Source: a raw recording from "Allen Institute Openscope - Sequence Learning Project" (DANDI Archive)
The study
Head-fixed mice on a running wheel passively watch three 2 s greyscale natural movie clips (A, B, C) while two-photon microscopy images four visual cortical areas at two depths each. Random-order sessions come before and after training sessions with the fixed order A-B-C. The study asks whether cortical neurons come to predict a learned sequence, and whether this is common to several areas.

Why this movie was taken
It is one of many recordings, not chosen for what it shows, and may be uneventful. It covers repeats 1-11 of 500 at the start of a training session, after 2 earlier ones. Awake male mouse 695164 (Cux2-CreERT2;Camk2a-tTA;Ai93), anteromedial visual cortex (AM), 179 µm deep. GCaMP6f in upper-layer excitatory neurons brightens when a cell fires. Left: fluorescence, fixed contrast. Right: same field as dF/F against each pixel's median in this clip, 0% (black) to +27% (white), more smoothed; flickering speckle is noise. 142 frames, about 0.42 s apart, each averaging 4 raw frames, so fast events are blurred; 0-59.32 s. Pixels 1.21 µm. Motion-corrected by the authors. Clips run back to back without grey gaps: A starts at 0.8 s, B 2.8 s, C 4.8 s, repeating about every 6 s. The mouse runs throughout (3 s means 28-49 cm/s).

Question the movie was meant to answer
Which cells, if any, change in fluorescence, when, and is this related to a particular clip or its place in the sequence?

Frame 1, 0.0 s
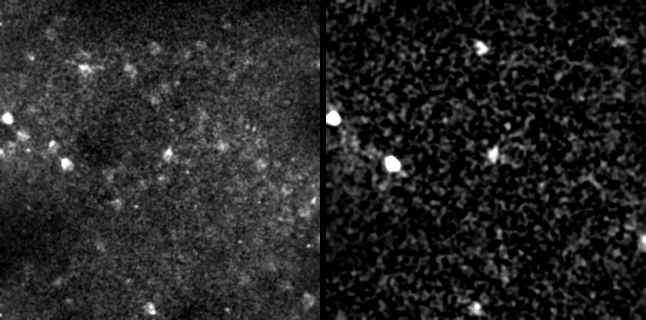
Excitatory neurons in the upper layers of AM, a higher visual area, receive input from primary visual cortex and thalamus, recurrent input from neighbours, feedback from other areas, and signals about running and arousal. When one fires, voltage-gated channels admit calcium, which binds GCaMP6f and brightens the soma. In other work this sensor rises within tens of milliseconds and decays over several hundred, so each frame reports recent spiking, not single spikes. The experiment asks whether repeated A-B-C makes these cells respond to a clip's content, or come to anticipate it from its place in the order. The mouse has had only two earlier training sessions, so some learning may already be present.

The network is now sparsely active: about half a dozen scattered cells stand above their own median, most strongly one at the field's edge and another a short way inward, with a third strong one in the upper field, while most somata remain dim, at baseline. Diffuse signal around the edge pair could be neuropil, the local axons and dendrites. The dark patches are probably blood vessel shadows.

Clip C has been showing for about 1.2 s and A follows at 0.8 s, so these cells could be responding to C. Running or ongoing activity could equally drive them, and one frame cannot separate these or show expectation of A.

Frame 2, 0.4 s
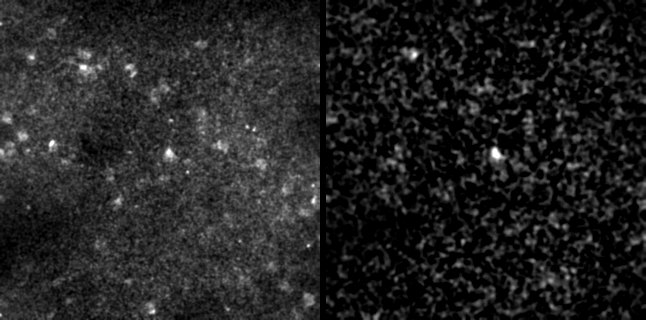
Most of the cells that were active have stopped firing, and calcium clearance and unbinding from GCaMP6f have brought them back towards baseline. The edge cell, its strongly active neighbour further inward and the upper-field cell all fall to near their medians in one frame, and the diffuse signal around the edge pair largely fades too, which fits a brief burst of local activity ending. They had probably stopped spiking before or early in this interval. Nearby somata stay in register and in focus, so movement is an unlikely cause.

The central cell stays elevated, so it has probably kept spiking or fired again. A cell in the upper cluster rises modestly, a weak change that needs to recur before it counts as a response.

Clip C is in its last half second, so this turnover could follow C's changing content, or reflect running or ongoing activity. Anticipation of A, due at 0.8 s, is possible in principle, but nothing here shows it.

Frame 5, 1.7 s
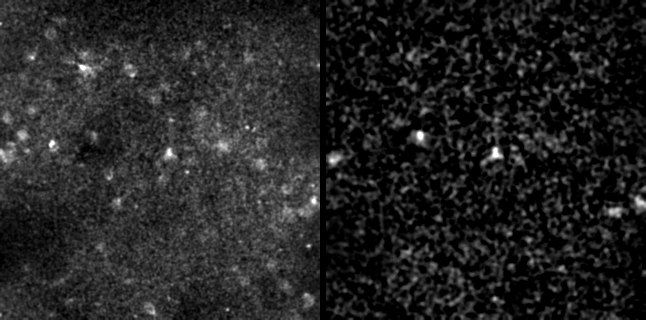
Clip A has now begun, and a few AM neurons fire one after another rather than as one volley. A cell at the field edge near the large vessel shadow rises as A starts, peaks about half a second in, and is already decaying, which fits a brief burst followed by calcium clearance. A second cell, beside the central dark patch, brightens more slowly and is strongest now, so it probably kept spiking or fired later. Two cells near the opposite edge rise only in this last frame.

The upper-cluster cell strengthened through A's first half second and then fell back, so its earlier weak rise was probably real activity, but it began before A. The central cell dipped and recovered, suggesting repeated firing not tied to the onset.

Staggered peaks would fit neurons tuned to different moments of the clip, but running-related or spontaneous firing would look the same in one presentation. The edge cell and the dark-patch cell are candidates to check when A returns near 6.8 s.

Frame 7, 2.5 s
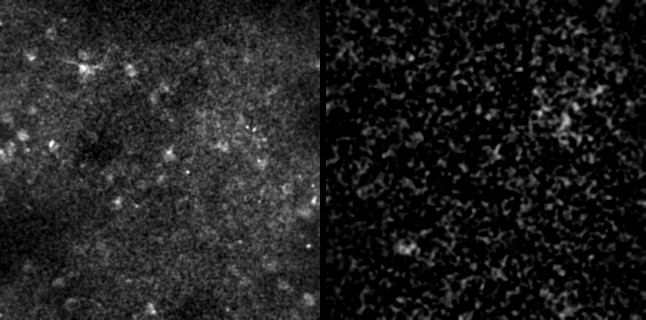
The AM neurons active during clip A hand over again and then mostly fall quiet before it ends. The dark-patch cell, rather than peaking at 1.7 s as I suggested, grows stronger at 2.1 s and is almost back to its median by 2.5 s. The edge cell by the large vessel shadow also brightens again at 2.1 s before dropping, so it probably fired a second time, which corrects my single-burst reading.

The central cell fades over both steps, as expected if spiking slows while calcium is cleared, and the two opposite-edge cells fade over the same steps. A cell in the lower field switches on at 2.1 s and is still weakly raised.

The dark-patch and edge cells fall together and steeply, most of the way within one frame. That fits bursts ending before the last frame, with GCaMP6f then losing calcium; the surrounding somata stay in register and in focus. The weak, patchy rise in the upper field is probably neuropil, the shared signal of local axons and dendrites. Late-A tuning is possible; B has not begun.

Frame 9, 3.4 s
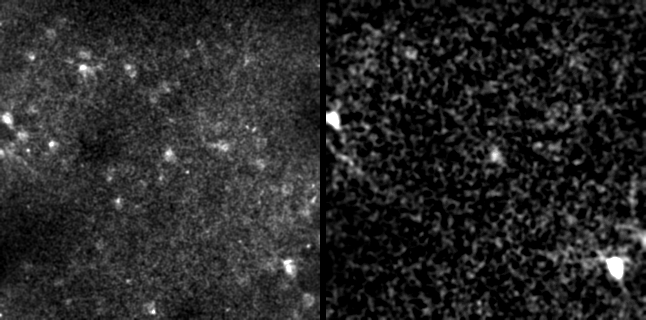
Two AM neurons fire strongly early in clip B, after a lull in which almost no cell stood clearly above its median. Both are near baseline at 2.9 s, then by 3.4 s the soma in the lower corner and another on the opposite edge reach the top of the dF/F scale, so each probably fired a burst of spikes. The opposite-edge soma is the one already active late in C at 0.0 s, so it is not exclusive to B. Thin processes brighten beside both, most likely dendrites where back-propagating spikes open calcium channels, though neighbouring axons could contribute. Surrounding somata stay in focus, which argues against movement.

The central cell, faintly raised at 2.9 s, climbs again, so it is active across the A-B boundary. The lower-field cell and the patchy upper signal have faded.

The onset falls within about 0.6 s of B's start, fitting a visual response to early B, but running-related or spontaneous bursts could coincide. Recurrence near 9.4 s would support clip tuning; with a fixed order, it could not by itself separate B's content from its place after A.

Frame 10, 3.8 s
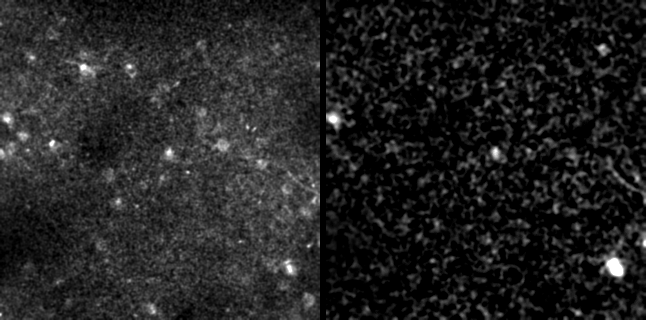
The two AM neurons that fired early in clip B begin to diverge. The lower-corner cell still exceeds the dF/F scale a second into the clip, so it probably kept spiking, although a large saturated transient could also outlast its burst. Its partner on the opposite edge is still strong but smaller and dimmer, as expected if firing slowed and calcium is being cleared.

The fine processes beside both somata have faded sooner than the cell bodies. Thin dendrites clear calcium quickly because of their high surface-to-volume ratio, and the surrounding tissue is steady, so the earlier halo was probably calcium in processes.

The central cell stays active well into B, a soma in the upper field begins to rise, and a small spot at the edge near the corner cell stands out. A long, thin neurite now appears further up that side; it could be a dendrite or axon of an active cell out of view. Sustained firing in B is possible, but needs the repeat near 9.4–9.8 s.

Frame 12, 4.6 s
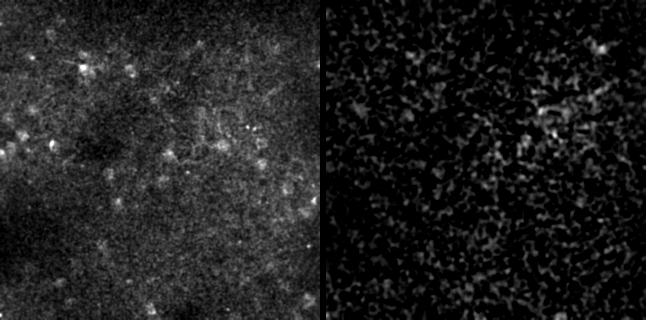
The early-B neurons go quiet, and activity shifts briefly to other AM cells before clip B ends. The lower-corner cell falls from above the dF/F scale to a weak trace by 4.2 s and is at its median by 4.6 s, while its opposite-edge partner is nearly back to baseline by 4.2 s. This limits their strong signal to roughly B's first second, so the sustained firing I considered is unlikely. The steep fall is like that of other cells after brief bursts here, so spiking probably stopped early in the step.

The central cell instead reaches a new peak at 4.2 s, probably after renewed spiking, then fades before B ends; its repeated activity across A and B argues against simple onset tuning. A soma in the upper field, weakly raised at 3.8 s, also peaks at 4.2 s and then declines.

By 4.6 s, patchy signal and ring-like outlines appear among the nearby somata. The tissue is steady to a fraction of a micron, so this is probably neuropil, many axons and dendrites active together. C starts at 4.8 s, within this frame's averaging, so the signal could be C's first effect, a late-B response or anticipation.

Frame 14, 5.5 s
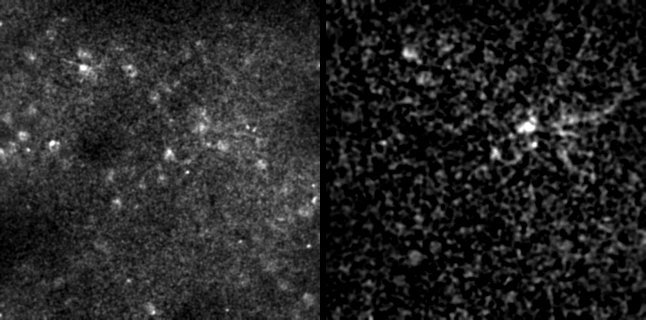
As clip C starts, few AM somata are active, though the patchy neuropil signal persists for another frame. Then one neuron among the somata on the far side of the central cell from the large dark patch switches on about 0.7 s into C. It is not clearly raised at 5.0 s, yet its soma exceeds the dF/F scale by 5.5 s, so it probably fired a burst. Thin branches brighten beyond it, one long and curving. They could be its dendrites, invaded by back-propagating spikes, but a gap separates them from the soma and similar strands were already present at 4.6 s, so they may belong to another cell.

The tissue stays in place and in focus, so the changing fine structures are more likely different processes becoming active than a shift of the plane. The central cell is modestly raised again, now in a third clip, further weakening any clip-specific reading. An upper-cluster cell also brightens at 5.5 s.

An early-C response is possible; the new cell should recur near 11.5 s if so.

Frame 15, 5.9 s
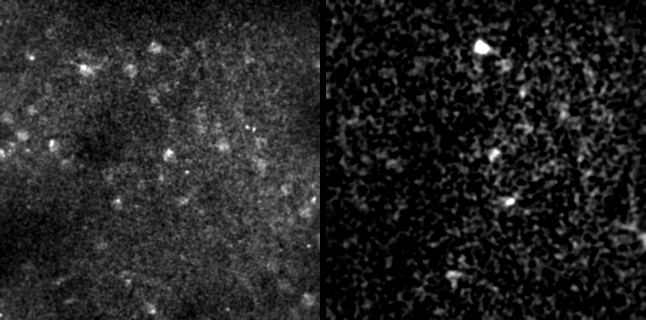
Activity in AM passes to a different set of neurons about a second into clip C. A soma in the upper field, not clearly raised at 5.5 s, now exceeds the dF/F scale, so it probably fired a burst. It stands out as a compact cell body in the raw fluorescence too. It is the upper-field cell that was active at 0.0 s, also about 1.2 s into C, making it the first cell to recur at the same point of a clip. The central cell also strengthens slightly, suggesting renewed spiking, again without preference for one clip.

The early-C cell falls to about half its height, and the branches beyond it and the upper-cluster cell's signal have gone. A brief burst followed by calcium clearance would do this, and the tissue shows no shift that could explain it.

Elongated signals appear below the central cell and in the lower field; with the focus steady, they are probably newly active cells or dendrites. The upper cell is the clearest mid-C candidate, to check near 11.9 s.

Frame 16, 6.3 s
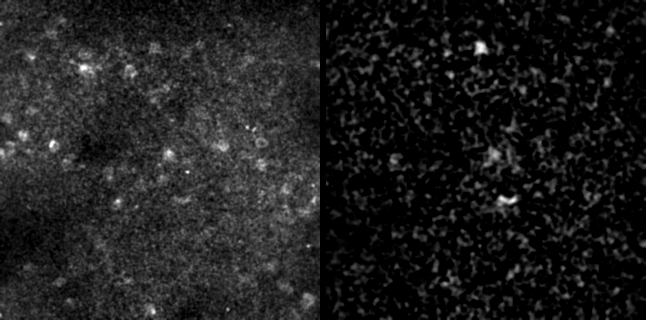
Activity in AM declines about 1.5 s into clip C, with no new strong cell replacing the ones that were firing. The upper-field cell remains well above its median but is dimmer than at 5.9 s, as expected if its burst has slowed or stopped and GCaMP6f is losing calcium. It fades more slowly than the early-C cell did, so its burst was probably longer or later.

The central cell weakens and its signal spreads into a diffuse patch. The elongated signal below it persists but changes from a compact spot to a crescent. This is probably cytoplasm curving around a nucleus, since GCaMP6f is largely kept out of the nucleus, or a short dendrite; its persistence in steady tissue supports real activity.

The lower-field and edge signals fade. C has not ended, so no response to returning A can be judged yet.

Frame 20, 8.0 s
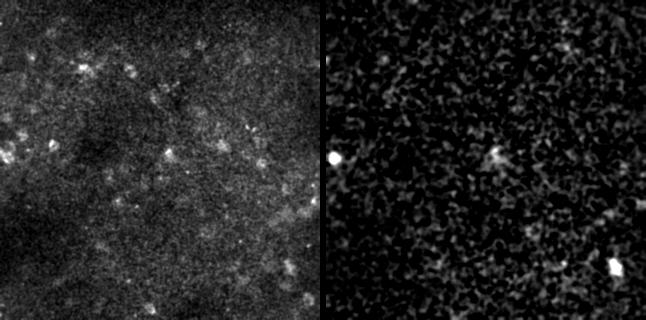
The AM network shows a second repeated pattern: the edge cell by the large vessel shadow fires early in returning clip A. Its soma is strongly raised at 7.2 s, near its median at 7.6 s and bright again at 8.0 s. The two rises, about 0.4 and 1.2 s into A, resemble those of the first presentation. Tuning to two moments of A would explain this, but two presentations cannot exclude chance. Its position at the border means tissue movement could also cut its signal, especially during the 7.6 s dip. An opposite-edge cell that rose about a second into the first A is also raised at 8.0 s. A's content and its place after C remain inseparable.

The dark-patch cell does not clearly recur, weakening its late-A candidacy. The lower-corner cell that fired early in B exceeds the scale again at 8.0 s, this time late in A, so it is not tied to B. The central cell falls near baseline after A begins, then recovers, again without clip preference.

The mid-C upper cell was already quiet by 6.7 s, and the crescent fades just after it.

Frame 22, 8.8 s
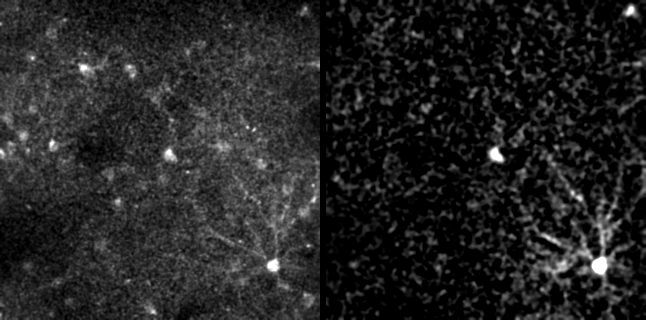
One AM neuron near the lower corner fires strongly at the A-B boundary. Its soma is not clearly raised at 8.4 s, yet by 8.8 s it exceeds the scale and several radiating dendrites brighten with it, most likely because back-propagating spikes opened calcium channels along them. These branches converge on the soma, making this the clearest soma-dendrite assignment so far, and the tissue stays in place, so the arbor reflects activity. It is not the neighbouring cell active at 8.0 s, which is dimmer at 8.4 s and then silent; a third soma nearby brightens at 8.4 s.

The edge cell fades by A's end, roughly as in the first presentation, modestly supporting its A candidacy. The central cell strengthens across A's end, again arguing against simple onset tuning, while a cell in the far upper corner stays active over two frames.

Because this frame averages about 0.42 s around B's start, late-A firing, anticipation and an early-B response cannot be separated.

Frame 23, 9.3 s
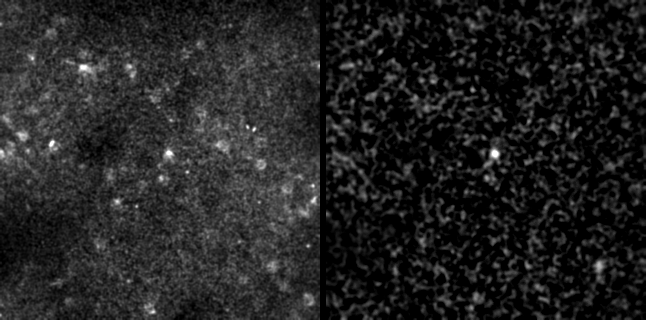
AM falls almost quiet about half a second into returning clip B, as the neuron with the bright arbor stops firing. Its soma drops from above the dF/F scale to a weak remnant, and its dendrites fade into the noise. This fits a short burst around the A-B boundary, with calcium then leaving the thin branches fastest, rather than sustained firing into B. The drop resembles that of other cells after brief bursts, and neighbouring somata stay in focus, so movement is not needed to explain it.

The central cell remains raised but smaller, having probably slowed its firing, and again spans A and B. The far upper-corner cell is silent.

This is nearly the phase at which two cells fired strongly in the first B, yet no comparable pair appears. That weakens the early-B response, although trial-to-trial variability is common in visual cortex and the next frame still matters. Nothing here supports anticipation of B.

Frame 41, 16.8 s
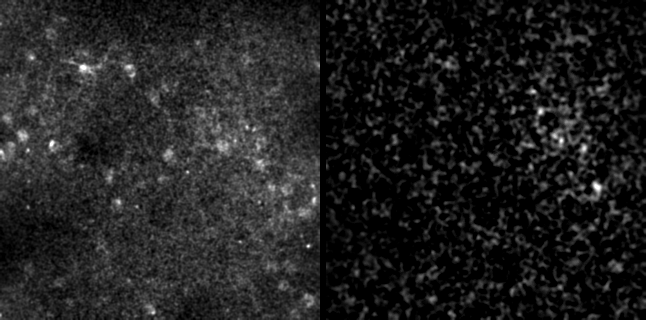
Two AM neurons now look reproducible at particular times in the sequence. The upper-field cell fires about 1 s into C at 11.8 s, the third C in which it has been active at this delay. It also fires strongly about a second into B, at 9.7 and 16.0 s, so it prefers C without being exclusive to it. The edge cell by the large vessel shadow exceeds the scale at 13.9–14.3 s, its third A presentation in a row, with nothing clear in between. An opposite-edge cell again rises about a second into A, at 13.9 s. Fixed order still leaves content and place inseparable.

Patchy neuropil signal returns in the upper field at 10.9 and 16.8 s, each time as C starts. The early-C cell does not recur near 11.5 s, weakening it.

Other activity is less clip-bound. An upper-cluster soma is strong at 14.3 s, and the bright-arbor neuron is raised at 14.7 s, just before B. A compact source near the far edge is active from 13.0 to 16.8 s, with a dip at 14.7 s, spanning A and B. The central cell fades after 9.7 s, with one brief return at 16.0 s. The early-B pair is silent at 15.6 s, further weakening it.

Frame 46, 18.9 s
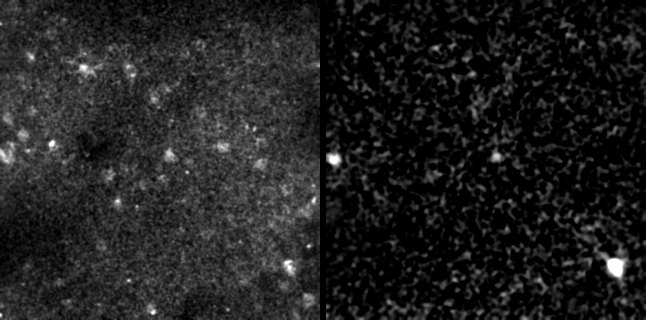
Clip C again recruits the upper-field cell about a second in. It is faint at 17.7 s, strong at 18.1 s and gone by 18.5 s. This is the fourth C in a row with nearly the same delay, counting the one under way at 0.0 s, making it the best mid-C candidate. The crescent-shaped cell below the central cell also brightens at 18.1 s, at nearly its first-C phase, so it is a second, less regular mid-C candidate. The compact far-edge source fades shortly after C starts.

By 18.9 s, as A returns, activity has passed to the edge cell by the vessel shadow and the lower-corner cell. Both were dim at 18.5 s. The corner cell, which fired earlier in B and in late A, probably fired a burst; a faint process leading toward it may be a dendrite. The edge cell has now risen in all four A presentations, though its timing varies. Because this frame straddles the C-A boundary, late-C firing, anticipation and a visual response remain inseparable. The central cell is modestly active again.

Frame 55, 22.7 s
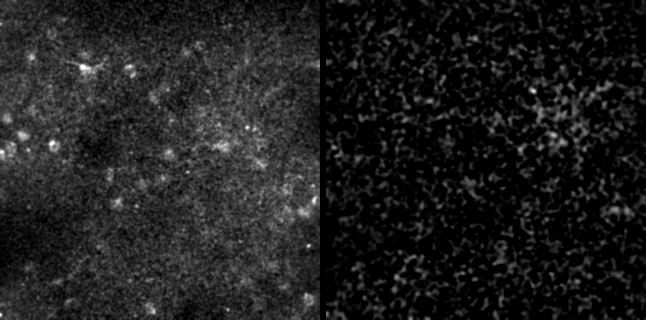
Firing passes among AM neurons through clip A and most of B, then gives way to a diffuse signal. At 19.4 s, about half a second into A, the lower-corner cell is fading, and a different neuron some 40 µm away exceeds the scale with its branches lit, probably from back-propagating spikes. It is not the neuron with the bright arbor at 8.8 s. The edge cell stays bright at 19.4 s but is quiet by 20.2 s, so its A-related firing came early this time, and the opposite-edge cell again rises about a second into A.

The upper-field cell fires strongly at 20.2 s, late in A, so its preference for C is not absolute. The dark-patch cell fires strongly about 0.6 s into B and is fading at 21.9 s, further weakening its late-A candidacy.

By 22.7 s no soma stands out, but patchy signal spreads across the upper field opposite the dark patch. It appeared at the same B-C boundary at 4.6, 10.9 and 16.8 s. That recurrence, in tissue that stays still, favours shared neuropil activity. The frame straddles C's onset, so late-B content, expectation of C and the first response to it are inseparable.

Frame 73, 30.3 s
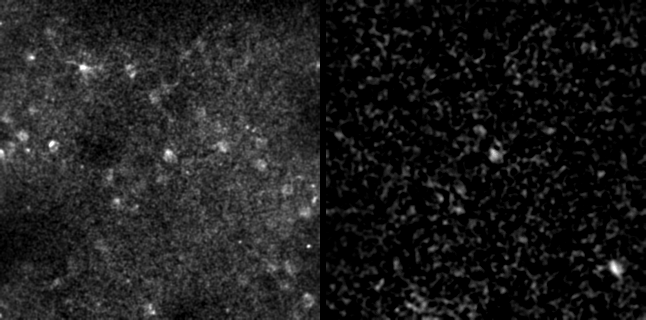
The upper-field neuron again fires strongly in clip C. At 24.0 s, about 1.1 s in, its soma exceeds the dF/F scale, the fifth C with nearly the same delay, and the crescent cell rises weakly alongside it. A small, weaker rise at 27.8 s, about a second into B, echoes its stronger B events, so it prefers C without being exclusive. At 29.9 s, 1 s into the next C, it rises only weakly, so its response varies in strength.

The edge cell by the vessel shadow fires at 26.1 s, about 1.2 s into A, and nowhere else in this stretch. That is its fifth A presentation in a row, which strengthens its candidacy.

Patchy signal returns in the same upper-field region at 29.0 s, just after C starts and not clearly before it, its fifth appearance at the B-C boundary. This favours shared neuropil input. A compact source near the lower border fires then too, as it did at 10.9 s, at the same moment of C. The lower-corner cell, with the central cell, is active by 30.3 s, late in C.

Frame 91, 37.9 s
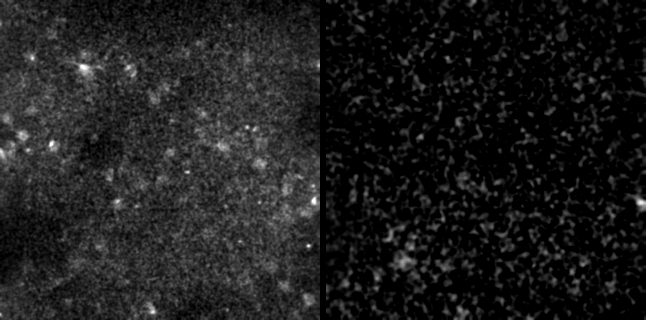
AM stays sparse, but its sequence-linked cells keep their timing. The upper-field neuron rises weakly at 34.1 s in B, then fires at 35.8–36.2 s, about 1.0–1.3 s into C, with the crescent cell weakly beside it. The edge cell first seen at 0.0 s fires in the same two frames. The central and lower-corner cells active late in the previous C are both near baseline at 31.6 s, as expected once spiking stops and calcium is cleared.

The dark-patch cell rises at 33.2–33.7 s, about half a second into B, near the phase of its strong B event, but it is also active early in A at 31.1 and 37.0 s, so it is not clip-bound. The lower-corner cell bursts at 37.0 s, just after A returns. Weak patchy signal reappears at 34.9 s as C starts, a sixth time.

At 32.0 and 37.9 s, about a second into A, the opposite-edge cell is raised, more strongly the second time, repeating its A timing. A diffuse patch near the vessel shadow at 37.9 s suggests neuropil or an out-of-focus cell. The A-candidate edge cell is only weakly raised early in both A presentations, so its response has shrunk.

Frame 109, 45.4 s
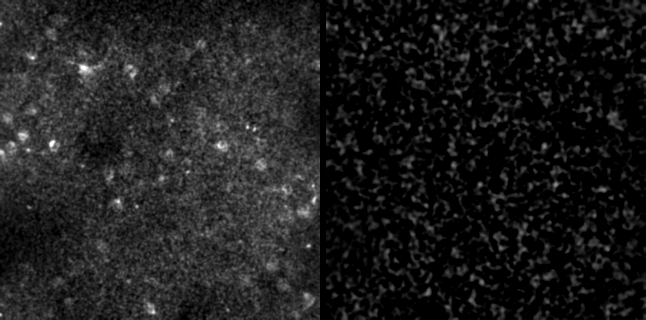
AM stays sparse through the rest of this cycle and into the next, with two strong, brief events. The upper-field neuron fires at 42.1 s, 1.2 s into C, after being barely raised at 41.7 s, and is quiet one frame later: its eighth C at nearly the same delay. The lower-corner neuron then exceeds its baseline strongly at 42.9 s, as A returns, and is silent by 44.2 s. It probably fired a burst; the short extension brightening with its soma may be a proximal dendrite. The same neuron fired close to the C-A boundary at 18.9 and 37.0 s, but also in B, late A and late C, so it is not reliably locked. Late-C firing, anticipation and an early-A response again cannot be separated.

Patchy neuropil signal appears at 40.8 s, straddling C's start, a seventh time. The opposite-edge source falls to baseline by 39.1 s, consistent with calcium clearance, and rises modestly at 43.8 s, again about a second into A.

The A-candidate edge cell stays near baseline through this A, so its response is not reliable on every repeat. The dark-patch cell is silent about 0.6 s into B, close to its earlier B responses.

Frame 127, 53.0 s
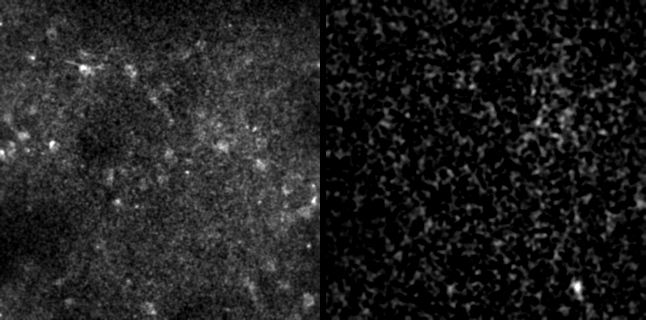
AM neurons again follow the sequence most clearly around clip C. The upper-field neuron and the crescent-shaped cell, both near baseline as C begins, are strong at 48.0 s, about 1.2 s in, and silent by 49.2 s, as expected after brief bursts. This is the upper cell's ninth C event at nearly the same delay, making it the best-supported clip-locked cell; the crescent cell fires at the same moment but not in every C.

Patchy signal spreads across the same upper-field region at 46.7 and 53.0 s, so it has now appeared at every B-C boundary. It brightens within about 0.2 s of C's start and is gone about half a second later, which fits a brief shared input evoked by C's onset or the end of B; anticipation of C remains possible.

The compact source near the lower border fires at 53.0 s, at the same phase of C as at 10.9 and 29.0 s. The neuron with the bright arbor fires at 48.8 s, at the C-A boundary rather than the A-B one, so it is not tied to B. A cell between the upper cluster and the vessel shadow fires strongly at 49.6 s, about 0.8 s into A, close to its phase at 13.5 s and, weakly, 43.8 s. The A edge cell stays quiet.

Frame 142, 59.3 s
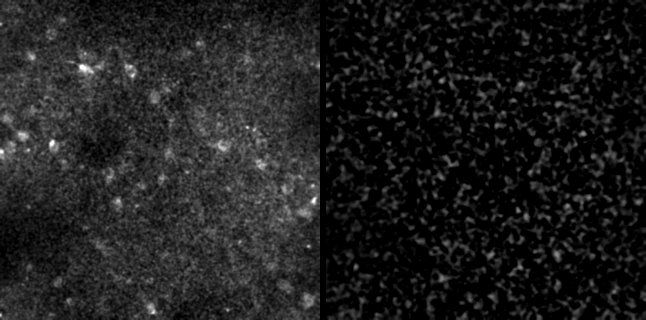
Clip C again recruits the AM upper-field neuron: its soma is near the top of the dF/F scale at 53.9 s, about 1.1 s in, and is at baseline by 55.1 s, as expected after a short burst. It has now been active at this delay in all ten C presentations that reached it, once only weakly. The crescent cell is weakly raised with it, and the source near the lower border has fallen silent.

As A returns, the edge cell beside the vessel shadow, the old A candidate, is strongly active at 55.1 s, while the central cell rises weakly. Its response had faded in the preceding A presentations and now recovers, so it follows A with variable strength. The cell between it and the upper cluster fires at 55.5 s, 0.6 s into A, near its earlier A phase.

AM is then mostly quiet, apart from a weak dark-patch rise early in B and a source at the border late in B. The patchy upper-field signal returns at 58.9 s, as C starts, and is gone by 59.3 s: brief, but present at all ten B-C boundaries.

Over this minute, one neuron follows C and one follows A convincingly, but fixed order cannot separate a clip's content from its place, and no cell shows clear anticipation.

